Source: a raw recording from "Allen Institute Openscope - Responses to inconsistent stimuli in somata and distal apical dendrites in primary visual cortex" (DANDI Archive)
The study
Mice were habituated to head-fixation on a running disc and to visual sequences with consistent features. Inconsistent events were then introduced over three sessions during two-photon imaging of pyramidal neurons in primary visual cortex, in one of four planes per mouse: cell bodies or distal apical dendrites of layer 2/3 or layer 5.

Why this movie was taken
It is one of many recordings (50 sessions, 13 mice) made to compare compartments and follow changes with experience; it was not chosen for what it shows. Awake male mouse 413663, 88 days old (Cux2-CreERT2;Camk2a-tTA;Ai93), layer 2/3 distal apical dendrites, 50 µm deep; a few cell bodies may lie in the plane. GCaMP6f brightens when calcium rises. Left: fluorescence. Right: dF/F against each pixel's clip median, black 0% to white +69%, so decreases are not shown. Squares flow rightward (nasal to temporal) at 50 degrees/s throughout; 25% reverse direction from 13.9 to 16.9 s. The mouse runs throughout (2 s means 9 to 34 cm/s; pupil 0.74 to 0.83 mm). 160 frames, 0 to 47.58 s, about 0.3 s each (9 raw frames averaged, hiding faster events); motion-corrected, smoothed, 1.04 µm pixels, no bleaching correction.

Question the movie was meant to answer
Does dendritic calcium signal change during the inconsistent flow or with running, and if so where and when?

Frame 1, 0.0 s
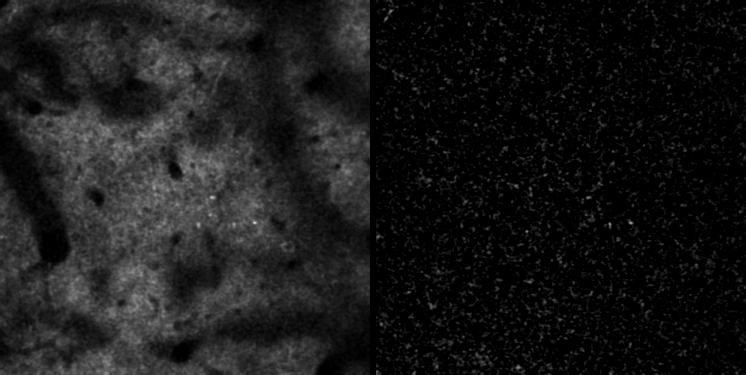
Pyramidal neurons of layer 2/3 send their distal apical dendrites up into this shallow plane of visual cortex, where the tufts intermingle as a glowing mesh too fine to resolve into individual cells. The sharp dark channels and holes are probably blood vessels, which lack GCaMP6f, while the broad blurred bands are probably shadows of vessels on the surface above.

In other work, tufts at this depth receive feedback from higher cortical areas and higher-order thalamus, along with neuromodulatory input linked to arousal and running. Calcium enters them through NMDA receptors and voltage-gated channels during synaptic input, back-propagating action potentials or local dendritic spikes, and GCaMP6f reports the rise. The experiment asks whether reversing a quarter of the squares, which breaks the learned flow, changes this signal, and whether running does so on its own.

For now the flow is consistent and the mouse is running, and the tufts show no widespread calcium rise: the dF/F map holds mostly faint speckle, much of it probably photon noise. A few small spots below the centre are bright in both panels, which fits calcium confined to short dendritic segments or spines, though one frame cannot establish that they are transients. Running therefore is not lighting up the whole plane at this moment.

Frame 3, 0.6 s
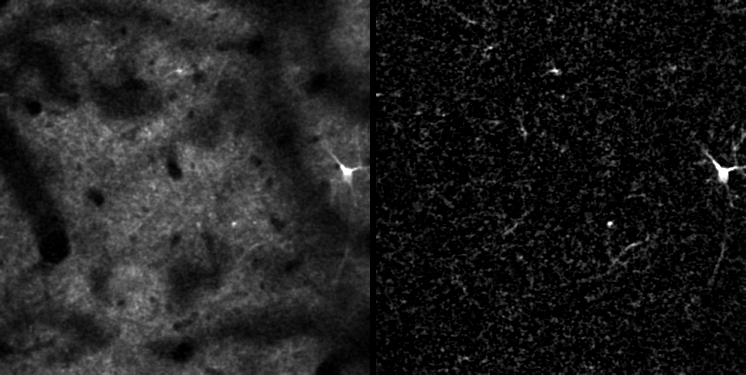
One neuron at the lateral edge of the field fires strongly: its thick core and the branches leaving it are lit by 0.3 s, and by 0.6 s the core is saturated in dF/F and more of its branches show. The core is broad enough to be a superficial layer 2 cell body, though a trunk where the tuft divides is possible. Calcium shared by core and branches fits a burst of action potentials invading the dendrites, or a large dendritic spike; 0.3 s averages cannot show which part led.

By 0.6 s, separate thin segments and a small branching node far from this cell also brighten, probably belonging to other neurons whose somata lie deeper. One of the small spots noted earlier flares while a neighbour fades, so these do behave like local transients. Most of the mesh stays quiet. The flow is still consistent, so such sparse events occur without any violation, and a link to running is untested.

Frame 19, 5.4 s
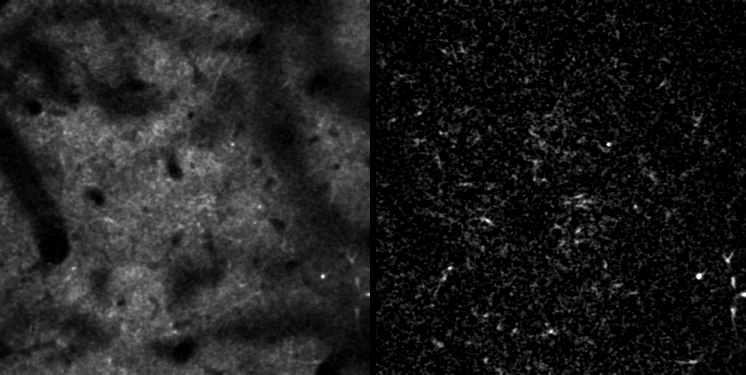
The strongly firing neuron at the edge falls silent: its core and branches are dim by 1.5 s and lost in the background by 2.1 s. In hippocampal dendrites GCaMP6f takes roughly 0.3 s to fall by half after a short spike burst (PMC5138832), so its spiking probably stopped soon after 0.6 s, and continued running did not sustain it. As it fades, many tuft segments elsewhere brighten together at 1.2 s, with thick branch pieces right beside its core, and most are gone by 1.5 s.

Activity then passes among scattered tuft segments. Spots and short branches light in different places from one moment to the next, as expected if separate neurons or branches act briefly, but some return: a cluster of four spots lights at 3.3 s and again at 3.9 s, and one small central spot flashes at 3.9, 4.5 and 5.4 s with dimmer samples between. At 4.8 to 5.1 s the plane is almost silent.

At 5.4 s more segments brighten together, many in the central mesh. A row of branch pieces also lights further along the same edge; the first neuron's core stays dark, so these probably belong to another cell. Shared feedback or arousal input could recruit them together, but a slight shift in focus could contribute. Flow is still consistent, so this clustering needs no violation.

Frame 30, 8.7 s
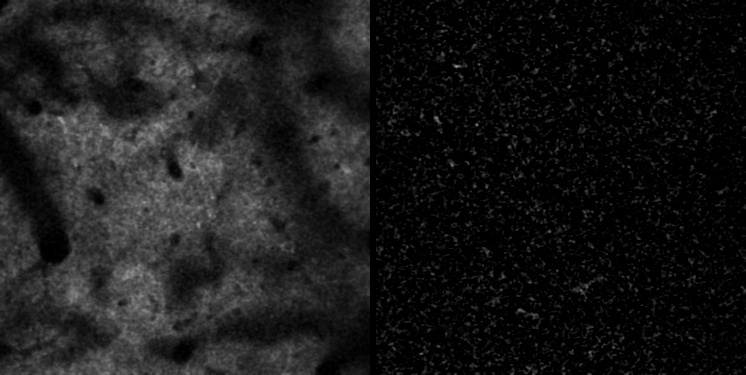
The central tufts reach a brief peak of shared activity, go quiet, and then some of the same dendrites light again. The faint streaks seen at 5.4 s sharpen by 6.0 s into a bright branched segment, and a separate branching node and scattered pieces join them while the edge row fades. By 6.6 s little more than a faint trace remains. The same branches rise and fall while the vessel outlines hold, which favours real calcium transients over a focus shift. At 8.4 s the branching node, its neighbouring pieces and a faint trace of the streaks return together, so they probably belong to one tuft or to tufts with common input.

At 7.2 s a neuron at the lateral edge fires, apparently the one active at 0.6 s. Its core and radiating branches light together; by 7.5 s the branches have largely faded and a weaker core remains, nearly gone by 8.1 s. Thin processes probably clear calcium faster because of their high surface-to-volume ratio.

By 8.7 s the plane is almost silent, although flow is still consistent and the mouse is running, so neither alone sustains activity.

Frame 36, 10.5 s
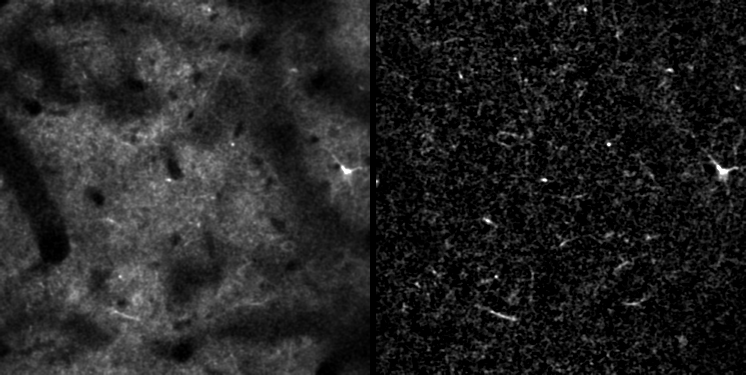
The edge neuron fires again, its third strong event so far, as many tuft segments elsewhere brighten with it. Its core is dark at 10.2 s but saturated by 10.5 s, with several branches lit. Such a rise within one sampled step again fits a burst of spikes or a large dendritic spike.

Before this, activity is sparse. A beaded branch and a thin straight process brighten briefly at 9.0 s and are gone by 9.3 s; a small spot lasts from 9.3 to 9.6 s, and faint patches of mesh appear at 10.2 s. At 10.5 s isolated spots and a long segment near the opposite corner light up, and the background mesh brightens by about 7% across the plane, suggesting shared feedback or arousal input. A small focus shift could add to the weaker, plane-wide part, but hardly explains so strong a signal in the edge cell.

Flow is still consistent, so broad coactivation occurs before any violation. Faster running did not drive it either: the mouse is slowing here, from 21 cm/s over 8 to 10 s to a mean of 9 cm/s over 10 to 12 s.

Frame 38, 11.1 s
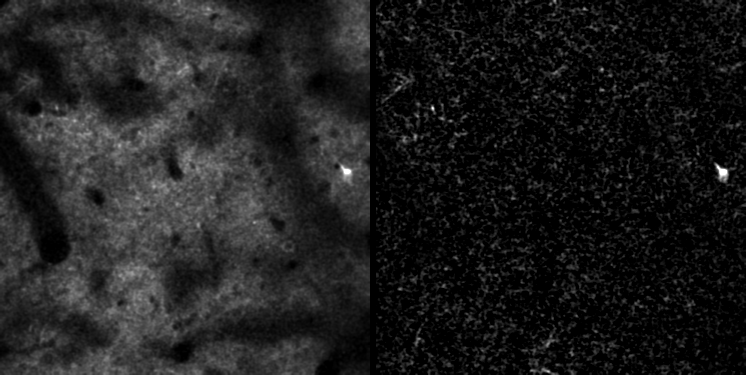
The edge neuron's calcium event spreads further and then retreats to its core. At 10.8 s its core looks larger and more of its radiating branches are lit; by 11.1 s only the core and the stub of one branch stay bright. The branches lose about two thirds of their signal in that step, while the core, though still saturated in much of dF/F, falls by a fifth or somewhat more in plain fluorescence. This repeats the 7.2 s sequence and fits faster calcium clearance from thin processes, although a few further spikes could also keep the core bright.

The other tufts do not share this time course. The segments lit with it at 10.5 s are mostly gone by 10.8 s, when a cluster of small spots and a branched segment light on the far side of the plane; by 11.1 s only faint traces and one spot remain there. The coactivation was therefore very brief, then passed to a different group, probably other neurons' tufts. A dim segment can drop out of sight in one step through ordinary indicator decay, although axial brain movement of a few micrometres, known from running mice (PMC7318612), may contribute for such thin processes. Flow remains consistent.

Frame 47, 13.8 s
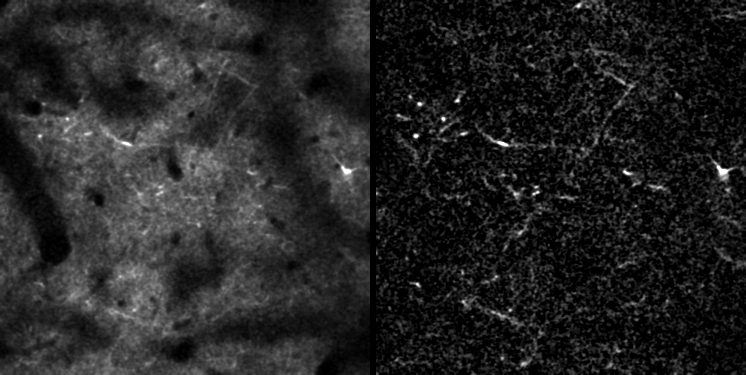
The edge neuron fires at least twice more as the plane moves from near silence to the broadest coactivation so far. Its core dims sharply by 11.4 s, then core and branches light together at 12.0 s and peak at 12.3 s. At that peak a group of dendrites beside it also lights, with a long process at the lateral edge; probably a second neuron, its neighbour, is active with it. The edge neuron's branches fade first, and a weak core remains at 13.2 s, again fitting faster calcium clearance from thin processes. Elsewhere only brief spots and segments appear, and by 13.2 s almost nothing else is lit.

By 13.8 s this neuron is bright again, most strongly where its branches meet the core, together with a long curved dendrite, a sharply bent process, central segments and a spot cluster where activity appeared at 10.8 s. The mesh brightens by 8 to 9%. Shared feedback or arousal input could recruit so many tufts, and the background brightening may include some focus shift.

The reversal begins at 13.9 s. This averaged frame may overlap its first moments, but with visual delay and indicator rise this is too early to credit the violation confidently; similar coactivation occurred at 10.5 s under consistent flow.

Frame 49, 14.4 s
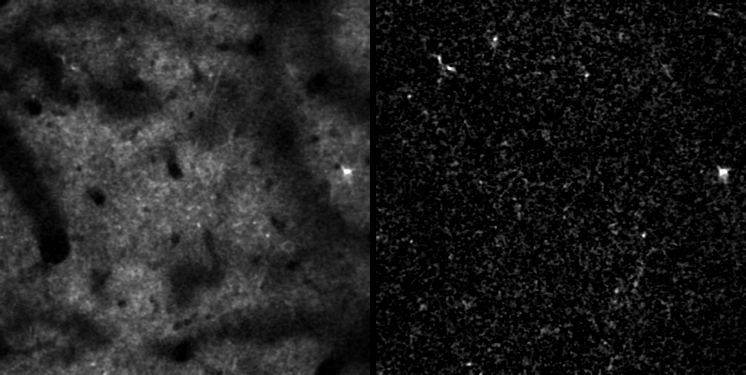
The first half second of reversed flow brings less shared activity, not more: most tufts that lit together at 13.8 s fall silent, so that burst probably belongs to the end of consistent flow, although its 0.3 s average may include the first moments of the reversal. The bent process, central segments and spot cluster are largely gone by 14.1 s. The curved dendrite keeps only its brightest stretch, which is lost by 14.4 s. The mesh follows, falling from about 9% above its usual level at 13.8 s to 5% at 14.1 s and 3 to 4% at 14.4 s.

The edge neuron's event peaks later, its core broadest with a branch still lit at 14.1 s, then shrinking to the core alone. This repeats its events under consistent flow. It was already strong at 13.8 s, so the violation probably did not trigger it.

Other dendrites light at 14.1 s, among them two long, nearly parallel processes with a bright node, and a short branched piece and isolated spots replace them by 14.4 s, resembling earlier sparse turnover. A small focus shift may contribute to such fast swapping of segments. Responses to the reversal could still develop, since feedback and dendritic signals may lag, but no new plane-wide rise has appeared so far.

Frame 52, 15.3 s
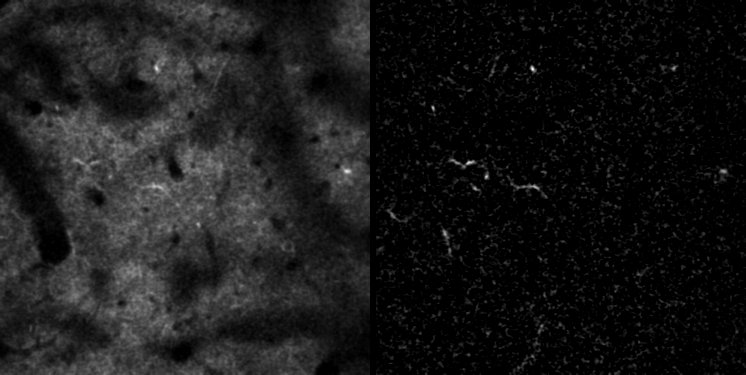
During 0.5 to 1.4 s of reversed flow, the tufts produce two brief bouts of activity separated by near silence, rather than a sustained response to the violation. At 14.7 s the two long, nearly parallel processes of 14.1 s light again, with a faint branching node and scattered short segments. Their return as a pair suggests branches of one tuft. Almost all are gone by 15.0 s, when the background mesh also dims. At 15.3 s a different set lights: a kinked branch, a curved dendrite and several short pieces nearby. Their clustering suggests one or two tufts, each invaded by spikes or a dendritic spike, although common input to several neurons is possible. Wholesale swapping within 0.3 s may again include a small focus shift.

The edge neuron's core stays bright through 15.0 s with little of its branches, then dims sharply by 15.3 s. A slight rise between 14.7 and 15.0 s suggests that a few further spikes prolonged it.

These bouts are no broader than those under consistent flow, so a single reversal cannot tie them to the violation.

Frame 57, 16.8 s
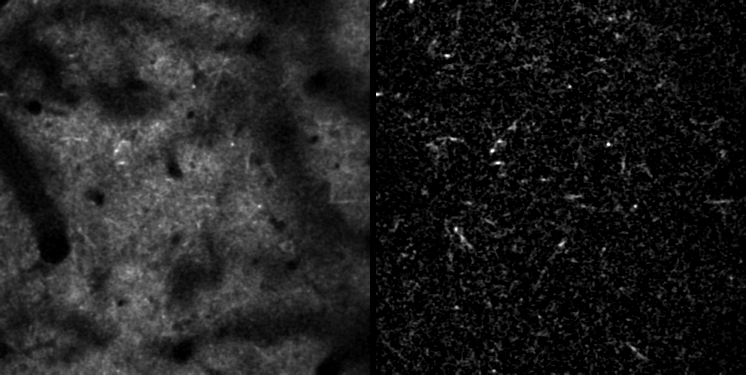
The tufts keep passing brief activity among small groups through the rest of the reversal, and they fall almost silent at 16.5 s while the violation is still on screen. Scattered spots and short pieces light at 15.6 s. By 15.9 s the pair of parallel processes and its bright node are active for the third time in the reversal, at 14.1, 14.7 and now 15.9 s, so one tuft or its shared input is repeatedly engaged. No clear activation of this pair was seen in the 13.9 s before, but three events cannot show that the violation drives it. A thin segment far away lights with it and persists through 16.2 s, so at least this one outlasts a single 0.3 s sample. At 16.2 s little else is lit beyond one bright short piece and a few faint branches.

At 16.8 s clustered spots and segments return across the plane as the background brightens. Shared feedback or arousal input could recruit them, but a straight-edged seam near the lateral edge suggests imperfect motion correction, which weakens that reading. With the reversal ending at 16.9 s, this is probably too early to be a response to restored flow.

The edge neuron stays dark from 15.6 s, so reversed flow did not sustain its firing.

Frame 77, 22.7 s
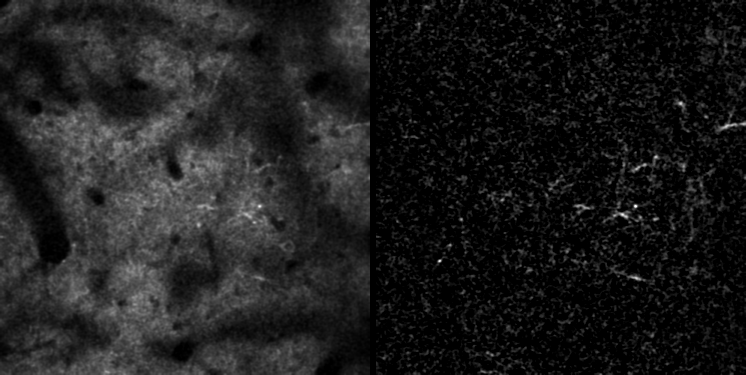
With the learned flow restored, the tufts quieten and then take turns in recurring groups, and the edge neuron fires again about 4.5 s after the reversal ends. Most segments active at 16.8 s are dark by 17.7 s, when a kinked branch and a few other pieces are lit, and by 18.9 s the plane is almost silent. At 19.2 to 19.5 s the parallel processes that were active during the reversal light more strongly than before, together with a dendrite at the lateral edge, so this group does not need reversed flow. A forked dendrite lights as a unit at 20.9 s.

The edge neuron's core and branches brighten at 21.2 to 21.5 s to about 40% dF/F, weaker than its saturating bursts, and fade by 21.8 s; probably it fires fewer spikes. At 22.1 s the central branching node seen at 6.0 and 8.4 s returns with its neighbours.

A dendrite at the lateral edge and a nearby oblique segment, the group that lit beside the edge neuron at 12.3 s, light at 20.3 to 20.6 s and again at 22.7 s. In layer 5 neurons of this area, calcium transients usually fill the whole tuft (PMC6974354), so each recurring group is probably one neuron, although layer 2/3 may differ and tufts could share input. Coming seconds after the reversal, this activity is probably not a direct response to its end.

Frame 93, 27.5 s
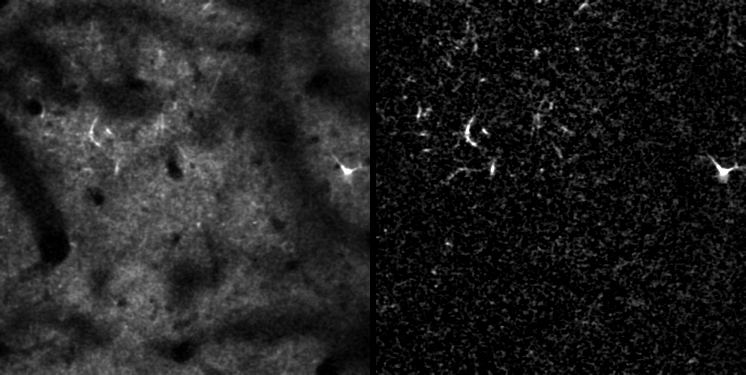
The edge neuron fires again at 27.5 s, its first saturating event since its core went dark during the reversal, after the weaker one at 21.5 s. Calcium climbs over three samples, faintly where the branches meet the core at 26.9 s, clearly at 27.2 s and to saturation at 27.5 s, so the spikes probably came as a growing burst rather than all at once. Its firing therefore recovers its full strength without a new violation.

Beforehand, tufts alternate between brief activity and near silence, and familiar groups return. The clustered activity of 22.7 s is mostly gone by 23.6 s, with the central spot still lit. The forked dendrite of 20.9 s lights again at 24.2 s, probably one neuron's branches sharing a spike, and the parallel processes follow at 24.5 s; both are dark by 25.1 s. At 25.7 to 26.0 s the arched dendrite and scattered pieces that form the group of 6.0, 8.4 and 22.1 s light together, with the central spot; by 26.6 s few spots remain. The return of whole groups in the same pattern favours calcium events in fixed sets of branches, though a repeated focus shift could add.

At 27.5 s a different curved dendrite and nearby pieces light with the edge neuron while much of the mesh stays quiet. Shared input or coincidence could explain this pairing.

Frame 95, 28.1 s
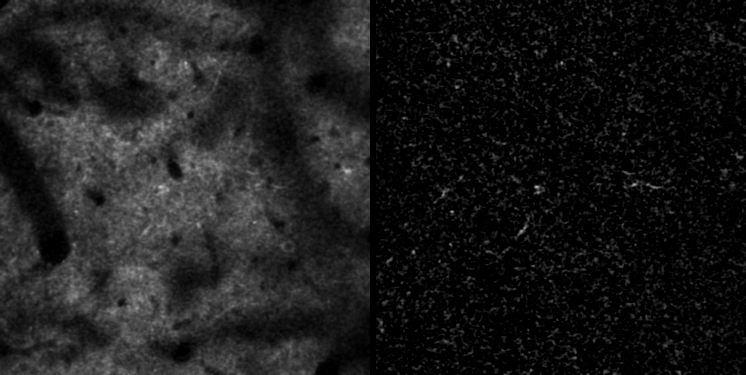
The edge neuron's event ends quickly, and the tufts active with it fall quiet almost together. Its branches are lost by 27.8 s while a weak core remains, and by 28.1 s the core has almost gone too. This matches the short event at 7.2 s more than the prolonged ones around 10.5 and 14 s, so the neuron probably fired a single brief burst with no later spikes to hold calcium up. The core again outlasts the branches, consistent with slower clearance from a thicker compartment.

The curved dendrite keeps only a broken remnant at 27.8 s and is dark at 28.1 s. A loss this fast may include a small focus shift as well as calcium decay. By 28.1 s a different, weaker set appears: a thin process toward the lateral edge, an oblique piece and a central spot, probably other neurons' tufts. Flow is consistent, so this coactivation starts and stops without a violation.

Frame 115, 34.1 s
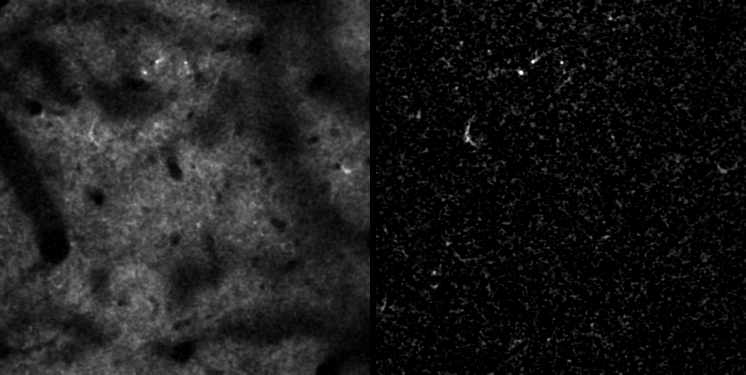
The edge neuron and its neighbour fire strongly at 32.3 to 32.6 s, under consistent flow and more than 15 s after the reversal ended. The edge neuron's core and branches light first, from darkness at 32.0 s to near saturation at 32.3 s. By 32.6 s a round patch beside it, a long dendrite at the lateral edge, several descending processes and oblique segments are bright too. These include the group that lit at 12.3, 20.6 and 22.7 s, and with so compact a patch they are probably the soma or trunk and branches of one second neuron. It stays visible to 33.2 s, after the edge neuron has gone dark, so the two are separate cells, perhaps sharing input or connected.

Around this, the tufts alternate between near silence and brief activity in recurring groups. The four-spot cluster of 3.3 s lights at 28.4 and 31.4 s. A cluster on the far side of the plane lights at 30.2 s, is silent at 31.1 s and partly returns at 32.0 s; the background mesh brightens both times, so a focus shift could help reveal it. Other dendrites light at 33.2 s, and the parallel processes at 33.5 s.

By 34.1 s a curved dendrite and separate spots are active, and a faint trace marks the edge neuron's branch bases. Their strength against a quiet mesh favours local calcium transients, probably spikes or dendritic spikes.

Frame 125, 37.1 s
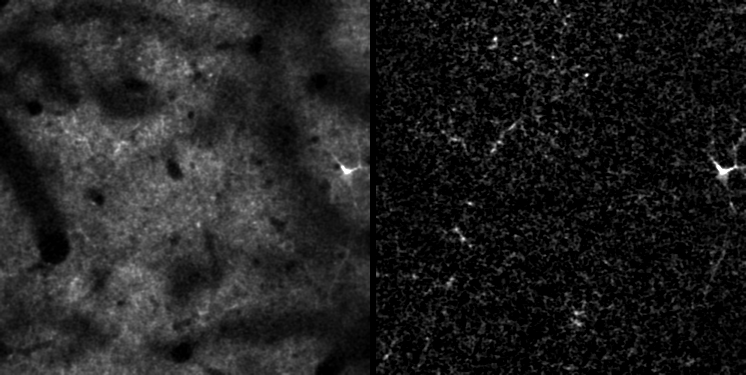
The edge neuron gives a weak calcium rise and later a strong one, both under consistent flow. A faint trace at its core and branch bases at 34.1 s strengthens at 34.7 s, as many tufts light elsewhere, including a straight central process and clustered branch pieces. The weak rise could reflect one or a few spikes, though the background mesh brightens too, so a focus shift may contribute.

By 35.0 s its core and most of those tufts are dark, while short processes next to it stay lit and so probably belong to another cell. A diffuse round patch nearby also persists, possibly an out-of-focus cell body.

Activity thins to isolated spots at 35.6 s and to little more than one short branch at 36.2 s. At 37.1 s the edge neuron's core saturates and its branches light, while an oblique central branch and scattered pieces brighten more weakly. A spike burst or large dendritic spike is again likely. Coming about 20 s after the reversal ended, this shows again that its strong events need no violation.

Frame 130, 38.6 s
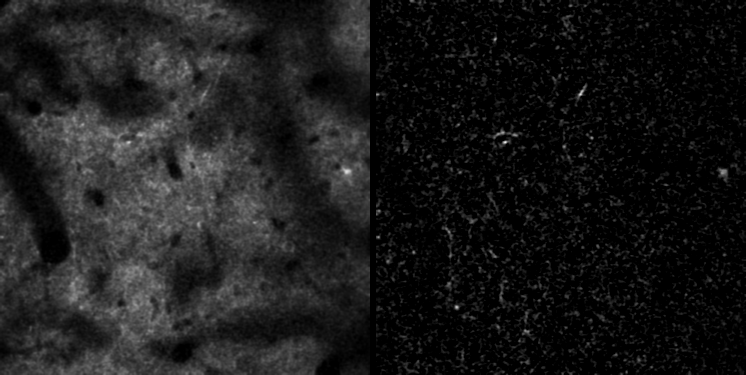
The edge neuron fires two bursts about 1.2 s apart under consistent flow. Its core is still saturated at 37.4 s, and by 37.7 s only a weak core remains. Core and branch bases rise again at 38.0 s and are strongly lit at 38.3 s, but at 38.6 s the core alone is faintly visible. A thin process further along the edge is visible with the core at 37.1, 37.4 and 38.3 s and missing at 37.7 and 38.6 s, so it may be a dendrite of the same cell invaded by the same spikes.

The core loses a little over half its signal between 38.3 and 38.6 s, the same rate as its other events, so ordinary calcium and indicator decay explains the drop. The branches again fall further than the core in the same step, fitting faster clearance from thin processes.

The background mesh stays about 4 to 6% above its usual level from 37.1 to 38.0 s and has settled by 38.3 s, just as the second burst peaks. This plane-wide rise therefore does not simply follow the edge neuron; summed weak activity in many tufts is likely, although a focus shift could add.

Elsewhere, two curved dendrites light at 37.7 s and are gone by 38.0 s. Several central segments join the second burst at 38.3 s; an oblique process and a short arch outlast it, suggesting other tufts with partly shared input.

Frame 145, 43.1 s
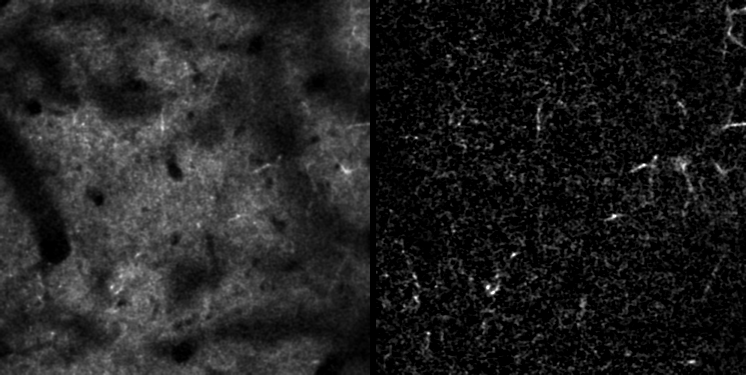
The tufts alternate between near silence and short bouts of activity, then produce a broad coactivation about 26 s after the reversal ended. The edge neuron's weak core and the leftover central segments are dark by 39.5 s. At 39.8 s the edge neuron gives a weak event, near 30% dF/F, as the sharply arched dendrite and its scattered companions light strongly against a quiet mesh. This is the group active at 6.0, 8.4, 22.1 and 26.0 s, which favours a real calcium event in one tuft or in tufts sharing input. The edge neuron is dark again by 40.1 s while the arch persists, so the two only partly share timing. The arch is gone by 40.7 s, and different sets follow: the forked dendrite with spots, then several separate central segments at 41.6 s. The neighbouring neuron's branches light faintly at 41.9 s, and by 42.5 s almost nothing is lit.

That neighbour returns at 42.8 s and strengthens at 43.1 s, its diffuse round patch, descending process and edge dendrite lit together, with a spot cluster on the far side and scattered segments. The edge neuron's branch bases and core brighten without saturating. Shared feedback or arousal input could recruit them, though the brighter background may include a focus shift. Flow is still consistent, so no violation is needed.

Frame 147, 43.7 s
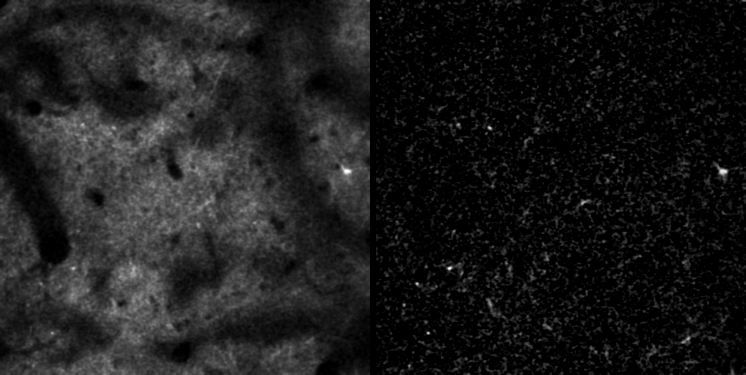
The edge neuron fires strongly just as the broad coactivation of 43.1 s breaks up. Its core saturates at 43.4 s with its branches lit, then at 43.7 s only a bright core and short branch stubs remain. A spike burst or large dendritic spike is again likely, so the signal at 43.1 s was probably the start of this event rather than a separate weak one. At 43.1 s core and branches had each reached roughly half of their 43.4 s level, so they rise together and these samples do not show which part led. The neighbouring neuron was already bright at 43.1 s, before the edge neuron's peak, the reverse of their order at 32.3 to 32.6 s, so neither cell consistently leads.

Most other tufts do not follow it. The spot cluster and most segments near the edge are gone by 43.4 s, while a central process strengthens and then disappears by 43.7 s. The neighbour's diffuse patch fades too. The mesh dims across the plane as these events end; a small focus shift could add to the loss of thin segments. Flow is still consistent, so this burst again needs no violation.

